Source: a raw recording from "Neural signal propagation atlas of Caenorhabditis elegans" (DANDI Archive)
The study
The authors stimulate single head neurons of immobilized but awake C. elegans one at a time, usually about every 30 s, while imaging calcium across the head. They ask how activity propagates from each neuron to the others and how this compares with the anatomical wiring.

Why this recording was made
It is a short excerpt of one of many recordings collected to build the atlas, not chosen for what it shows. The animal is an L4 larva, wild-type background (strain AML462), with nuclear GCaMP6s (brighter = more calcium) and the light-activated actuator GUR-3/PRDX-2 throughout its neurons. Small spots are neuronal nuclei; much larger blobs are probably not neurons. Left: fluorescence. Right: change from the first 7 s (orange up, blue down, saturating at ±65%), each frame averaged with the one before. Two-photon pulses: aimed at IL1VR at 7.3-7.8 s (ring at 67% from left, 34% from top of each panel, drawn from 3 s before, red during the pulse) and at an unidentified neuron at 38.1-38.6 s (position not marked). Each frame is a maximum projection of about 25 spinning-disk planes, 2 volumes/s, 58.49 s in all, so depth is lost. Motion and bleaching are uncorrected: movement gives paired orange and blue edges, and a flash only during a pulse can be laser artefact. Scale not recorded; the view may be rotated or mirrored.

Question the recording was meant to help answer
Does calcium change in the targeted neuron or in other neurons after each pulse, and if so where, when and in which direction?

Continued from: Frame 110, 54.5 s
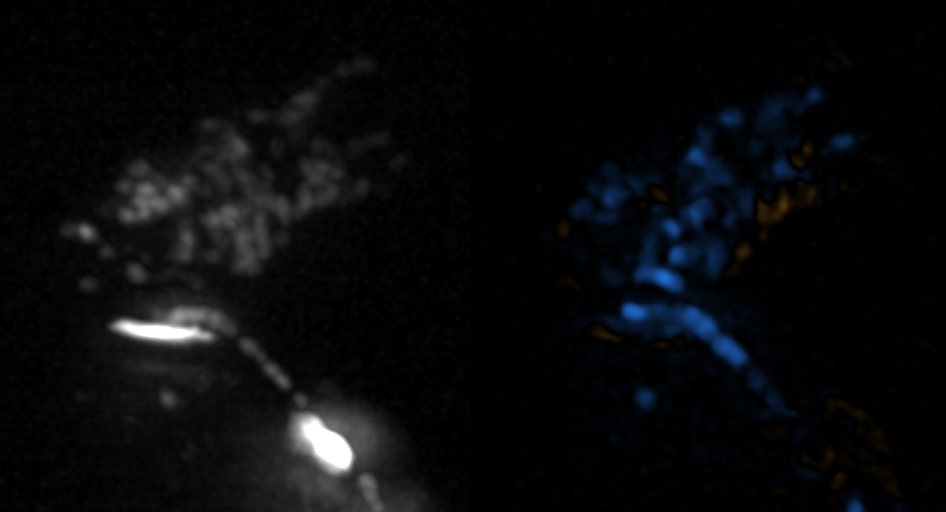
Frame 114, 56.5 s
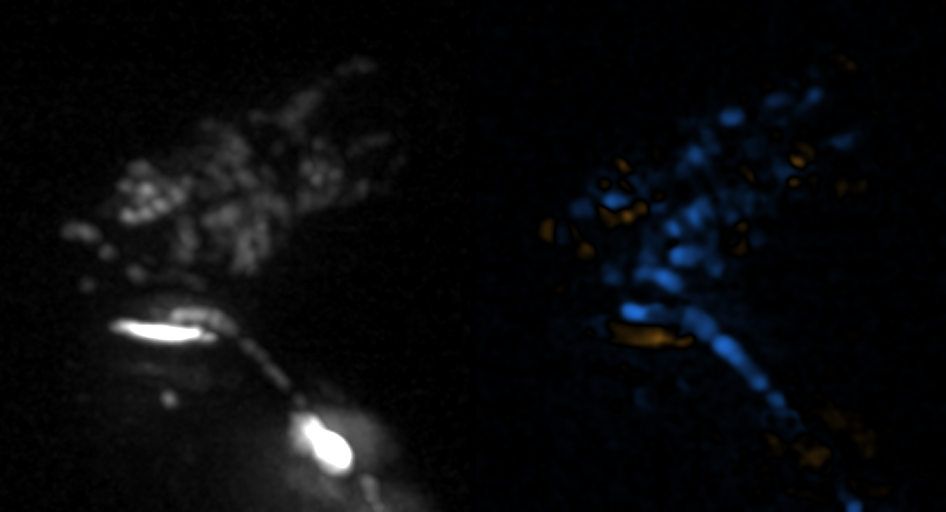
The head appears to be shifting again, and the modest increase in the neuron just behind the IL1VR site disappears with it. That band weakens at 55 s, breaks up by 55.5-56 s and is nearly gone at 56.5 s, while the streak's edge steadily strengthens and the neuron farther back along the cluster's edge partly reappears. At the cluster's far end, increases and decreases sit side by side across the same group of nuclei, and an isolated spot beyond the streak loses its decrease. Such widespread, simultaneous changes suit displacement or refocusing better than activation of separate neurons, so this weakens the renewed calcium entry I left open at 54.5 s.

The IL1VR site's edge keeps only a small remnant. The deep nuclei and bead string stay low through the shift, so their decline is not this movement; bleaching, slow drift or lower calcium remain possible. About 18 s after the second pulse, no neuron shows a response attributable to it.

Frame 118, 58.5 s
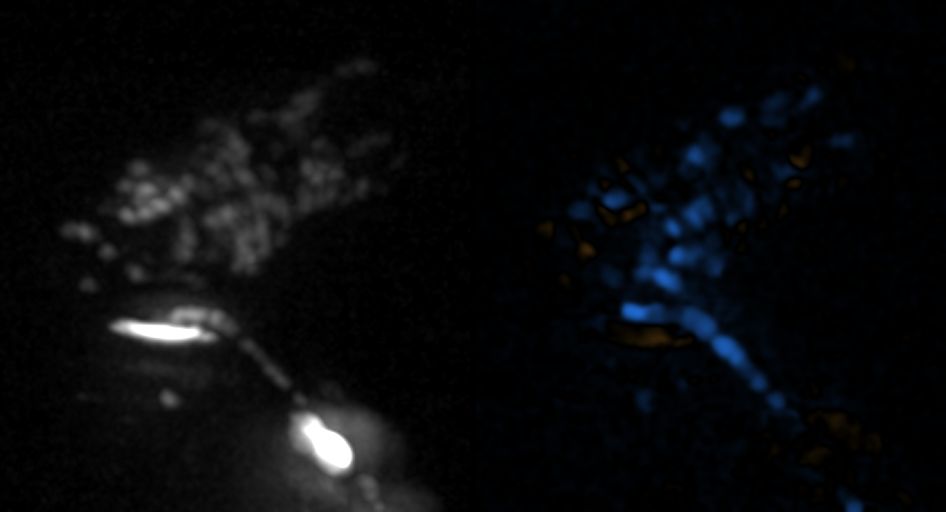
The head shifts back and forth once more, and no neuron adds a calcium response of its own. By 57.5 s the increases at the cluster's far end vanish, the streak's edge thins and the isolated spot beyond it regains its decrease; by 58.5 s all three largely reverse. Nuclear GCaMP6s should not change in step with a non-neuronal streak within a second, so small muscle-driven movement or refocusing is likelier. As the head relaxes, the neuron just behind the IL1VR site again shows only a faint, broken band, gone by 58.5 s, so its long activity has essentially ended.

The deep nuclei and bead string stay low throughout. Having lost far more than most of their neighbours, they may be neurons whose calcium fell, though uneven focus is not excluded.

The excerpt thus ends about 20 s after the second pulse without a response attributable to it. After the first pulse, a small immediate increase beside a dimmed target centre was followed over 3-8 s by larger rises around it, the strongest lasting more than 30 s in the cell just behind. That order is compatible with slow light-driven activity spreading locally, but one trial cannot separate it from spontaneous activity, and the lack of wider propagation does not show that the connections are missing.

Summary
Head neurons communicate through synapses and gap junctions around the nerve ring and more slowly through neuropeptides; nuclear GCaMP6s gives a delayed, smoothed view of their calcium. At rest (0-7 s), nuclei flickered weakly. Light aimed at IL1VR (7.3-7.8 s) produced a flash that collapsed within a volume, so it was mostly laser light. It left a step inside the target site: the central nucleus about a third dimmer, probably bleached, and one or two beside it about 25-35% brighter for several seconds. From about 11-15.5 s, three neurons near IL1VR gained calcium one after another. The most posterior (taking the nose to be on IL1VR's side) peaked at 18-19.5 s and soon fell; the one just behind IL1VR climbed to almost three times baseline, held there from about 19 to 27 s, halved its rise by about 32-34 s and was near baseline by 58.5 s. A nucleus at the target site's edge rose gradually from about 16 s to a peak near 25 s. Smaller rises appeared in isolated nuclei nearer the nose and at the cluster's far end. Deep nuclei and the bead string, probably ventral ganglion and cord neurons, declined progressively by 50-70%. The second pulse (38.1-38.6 s) left no visible flash; one neuron then appeared to rise but wavered with head movement. Small displacements of similar size ran through the whole recording and dominated once the calcium rises had faded.

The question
The movie answers this only partly. For the first pulse, the flash at 7.5 s is gone at 8.5 s, but one or two nuclei in the target site stay modestly brighter and the centre stays dimmer. The increase is probably real calcium; whether it is IL1VR slightly off the aim or a neighbour sharing the beam is unknown. Nearby neurons then rise, first at about 11-14 s and strongly at 15-20 s, with one sustained for more than 30 s. These increases are calcium rather than movement. Starting 3-8 s after the pulse, they fit slow light-driven activity, since a targeted neuron in another animal of this dataset climbs for about 10 s, but they may also be spontaneous. Decreases cannot be assigned to inhibition, because the bead string was already falling before the pulse. For the second pulse, the candidate rise at 40-42.5 s also occurred at 29.5-31 s, before it, and the target was not located. One trial cannot establish or exclude propagation.

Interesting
First, the neuron just behind IL1VR stayed active for over 30 s while its posterior neighbour rose for about 10 s. This could reflect a plateau-like state, lasting peptide input or direct stray light. I am fairly sure of the difference, but unsure of the cause. Identify the cells, repeat pulses and no-pulse controls, and test peptide-release mutants such as unc-31.

Second, the deep nuclei and bead string lose 50-70% of their signal while the typical nucleus loses about a tenth. Uniform bleaching should remove similar fractions, so falling calcium in a subset of cells, perhaps after earlier activity or with a change in motor state, is a good candidate; focus drift could contribute. My confidence is moderate that it is not bleaching alone and low about the cause. A calcium-insensitive nuclear marker with motion-corrected volumes would separate these.

Third, displacements of the bright streak recur every few seconds from the start, and many nuclei brighten or dim in step although they barely move in the plane. Residual muscle contraction or pharyngeal pumping may shift or refocus the head, though 2 volumes/s would miss individual pumps. I am fairly confident of movement, not its source. Fast transmitted-light imaging or muscle calcium imaging could identify it.

